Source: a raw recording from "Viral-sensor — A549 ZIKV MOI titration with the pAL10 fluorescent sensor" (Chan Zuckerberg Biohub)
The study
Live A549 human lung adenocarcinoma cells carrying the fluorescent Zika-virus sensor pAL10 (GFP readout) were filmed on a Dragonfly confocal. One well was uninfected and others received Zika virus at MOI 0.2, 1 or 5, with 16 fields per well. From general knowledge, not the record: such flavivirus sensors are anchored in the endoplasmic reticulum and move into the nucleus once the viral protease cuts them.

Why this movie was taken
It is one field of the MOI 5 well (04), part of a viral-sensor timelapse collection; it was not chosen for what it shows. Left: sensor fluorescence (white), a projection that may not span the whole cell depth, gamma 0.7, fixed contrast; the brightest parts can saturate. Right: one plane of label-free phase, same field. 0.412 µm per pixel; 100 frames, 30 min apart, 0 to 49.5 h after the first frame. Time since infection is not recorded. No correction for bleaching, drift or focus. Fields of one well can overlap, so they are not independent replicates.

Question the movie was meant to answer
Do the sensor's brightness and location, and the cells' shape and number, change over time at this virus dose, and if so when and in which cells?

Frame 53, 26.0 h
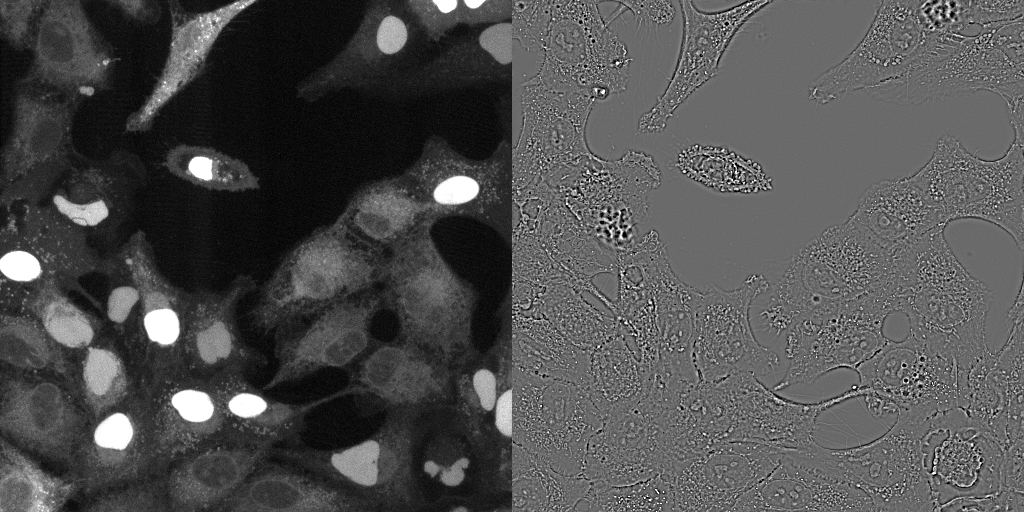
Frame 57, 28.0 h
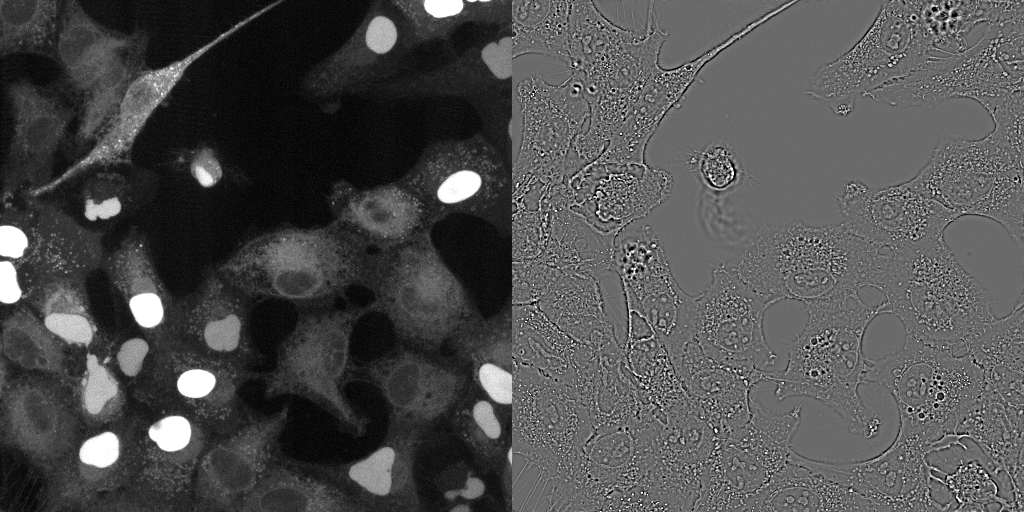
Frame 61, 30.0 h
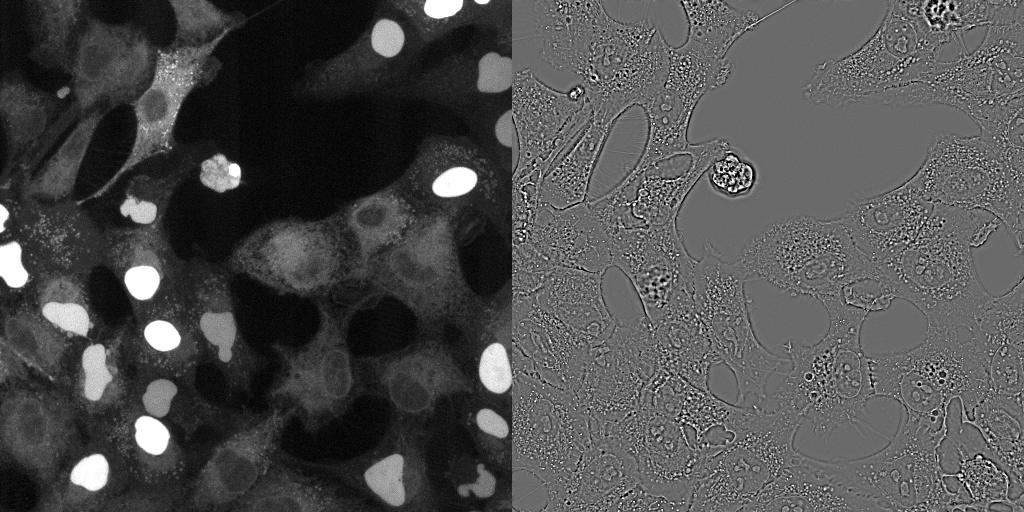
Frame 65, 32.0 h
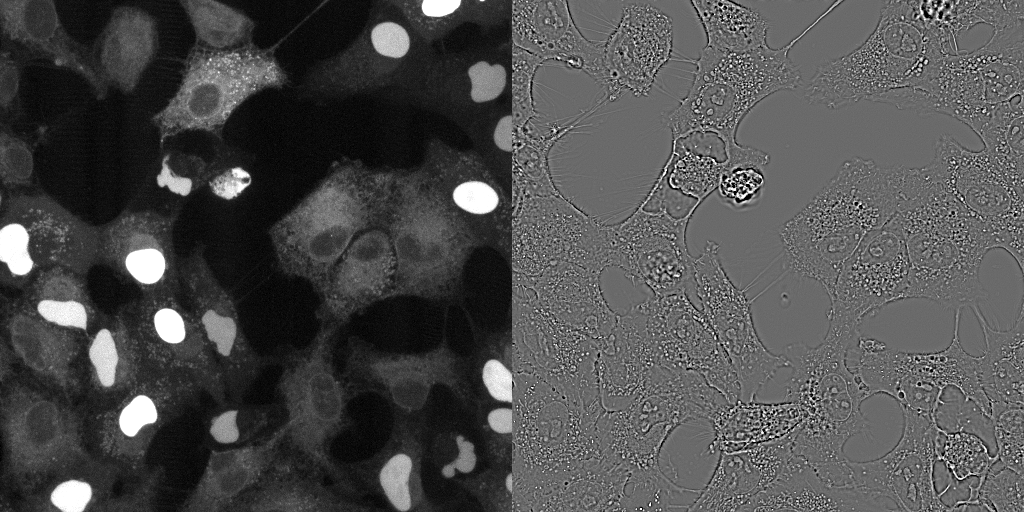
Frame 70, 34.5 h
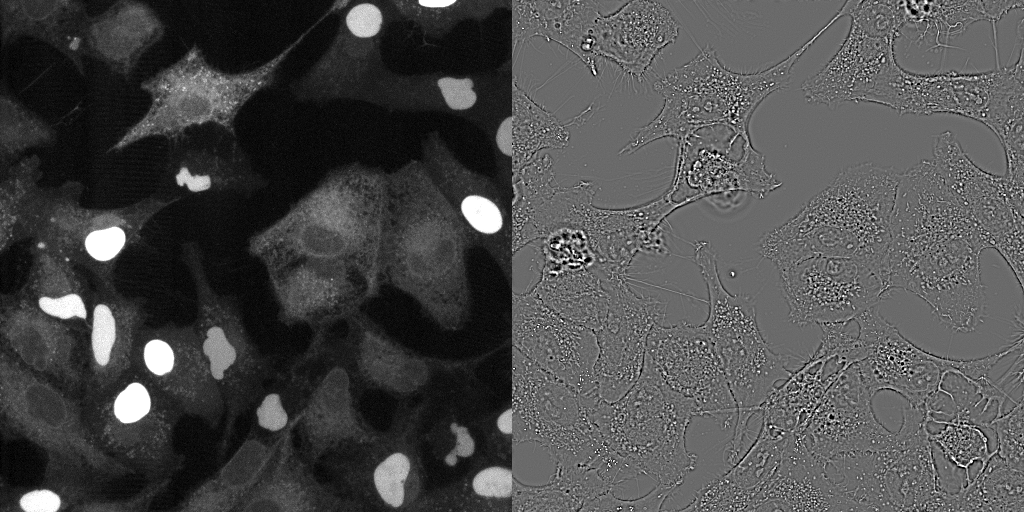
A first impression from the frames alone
A rounded body of intermediate sensor signal sits against one side of the saturated nucleus and travels with it. Seen: in more than one positive cell a smooth, dimmer cap abuts the bright nucleus (about 25-31 h in the lower-left cells). In the migrant it lies in a concave face of the nucleus at 33.5-36.5 h and is still beside it at 39.5-40 h. The notes mention it in one cell only. Established: flaviviruses gather ER membranes into perinuclear replication areas. Inference: the cap could be such a compartment holding uncut sensor. A second nucleus, crowded ER or the Golgi region is also possible.

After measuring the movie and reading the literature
Smooth sensor-bright body beside nuclei of infected cells
In about a third of the sensor-positive Zika-infected cells sampled, a smooth, moderately bright body sits against one side of the nucleus and, in the one cell followed, travels with it; it is most likely, though untested here, the already known membrane compartment in which the virus replicates.

What the body is cannot be shown here: no viral RNA, viral protein, ER, Golgi or DNA is marked, one colour cannot separate cut from uncut sensor, and time since infection is unknown.

That it exists is shown. In a shuffled sheet with nuclei masked, I scored a clear cap in 10 of 32 positive cell-frames from three MOI 5 fields (about 7-8 cells) and in 0 of 32 uninfected ones; with doubtful cases, 17 against 3. Mask shape gave away the class, cells recur, and the fields share one well, so this is support rather than proof. An earlier sheet gave 12 clear of 64. Most positive cells have no clear cap.

The left-edge migrant is the best case. A rough juxtanuclear cloud at 22.5 h became a smaller, smoother body by about 28 h and stayed beside the nucleus to 40 h, during which the nucleus moved about 70 µm. Its signal held at 0.30-0.32 from 27 h, about three times the cytoplasm. It forms a plateau with an outer edge on one side only, which a halo would not. Projection could still stack overlapping ER in single cells elsewhere, but hardly over hours in this moving one. Indentation of its nucleus is shallow. The other cap followed, in a daughter cell, dimmed and lost its edge.

The likeliest identity, by inference, is the perinuclear Zika replication compartment, as the first reader proposed. The nearest paper opened, PMC8699624, shows ER condensed beside a bean-shaped nucleus in Zika-infected cells. PMC13288479 shows replication vesicles on one side of the nucleus in A549, and PMC10754076 shows live convergence into 50-300 µm2 compartments. What remains new is only the readout, a single-colour protease sensor in moving live cells.

Several measurements count against a firm claim. The share of cells is well below the published 79-80% or more. The migrant's cap shrank, from 97 to 40 µm2, where published ones grow. Uninfected cytoplasm was at least as smooth as caps, and edge steepness did not separate classes. Uninfected cells have one-sided ER clouds, and their bright uncut ER might hide a similar body. Ordinary ER or Golgi, unmasked by loss of cytoplasmic sensor, is therefore a real rival. A second nucleus is unlikely, since cut sensor would fill it. A suspected ring failed its null test.

A sensor pool sheltered from the protease is possible but untested, and the dimming daughter speaks against it as a rule. No source paper was found.

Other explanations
1. Ordinary crowded ER, Golgi or centrosome region, unmasked as the rest of the cytoplasm empties of sensor (about 0.22). For: uninfected cells have one-sided ER clouds; polarity is 1.40 and 1.60 in uninfected nuclei (n=12, 3) and 1.58 in cap-free positive cells (n=42); uninfected cytoplasm was even flatter and less grainy than caps (texture 0.11 against 0.16, flatness 0.02-0.04 against 0.05), so smoothness by itself is not specific. Against: caps reach polarity 2.08, are rounded with an edge and ringed by puncta, and 0 of 32 uninfected cells showed a clear one; but clear caps were chosen by eye.
2. Aggresome-like body that is not viral (about 0.04). PMC13288479 describes the Zika cluster in A549 as aggresome-like, so the two overlap.
3. Second nucleus or micronucleus (about 0.03). For: size, and a bridge joins the daughters after division. Against: cut sensor would fill an intact nucleus; the cap stays near 0.3 with no nucleoli seen in phase. A ruptured one is not excluded without a DNA stain.
4. Halo, projection overlap or a neighbour cell (about 0.01 for the migrant; possible for single crops elsewhere). The projection could stack ER above or below the nucleus edge into an apparent cap, and saturation hides the true nuclear border. Against, in the migrant: one-sided plateau with an edge in separate frames over hours while the cell moved about 70 µm. No averaging or excerpting was applied.

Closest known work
Nearest: PMC8699624 (opened). Zika ER condenses into one toroidal or spherical viroplasm beside the nucleus in 79% of infected SNB19 cells at 24 hpi, the nucleus typically concave next to it. Same: position, shape, indentation. Differs: SNB19, ER and viral markers in mostly fixed cells, no protease sensor.
PMC13288479 (opened): Zika and West Nile replication vesicles cluster on one side of the nucleus at the MTOC in A549, aggresome-like, vimentin-caged. Same cell and virus; fixed immunofluorescence.
PMC10754076 (opened): live super-resolution in Zika-infected HeLa; ER clusters converge into perinuclear compartments of 50-300 µm2. Same: live ER condensing; differs: dedicated ER marker, HeLa.
PMC13517270 (opened): NS3 alone builds a similar compartment.
PMC9640912 (opened): FlavER sensor, dengue; perinuclear ER signal, read by a separate KDEL marker, rises with nuclear reporter.
PMC12336820 (opened): same reporter family; no residual cap in the passages read.
PMC7708840 and PMC8435300: abstracts only.
Left as new: only that a single-colour protease sensor shows such a body for hours in moving live A549 cells, a change of readout.

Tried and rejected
Toroidal ring in the daughter's cap: no better than the null search in uninfected cytoplasm; no fit at frames 55-57 and a false hit at the cell edge at frame 53.
Automatic separation of caps from ordinary juxtanuclear ER: edge fall did not separate (clear 0.31, cap-free 0.29), texture and flatness went the other way against uninfected cells, polarity separated but in cells chosen by eye.
Strong nuclear concavity in the migrant: not found by solidity.
Blind scoring: attempted with masked nuclei, only partly blind.
Bleaching as cause of the changes: median signal in uninfected fields was steady over the same frames (0.18-0.21).
A check failed on an attribute error; rerun as a check.

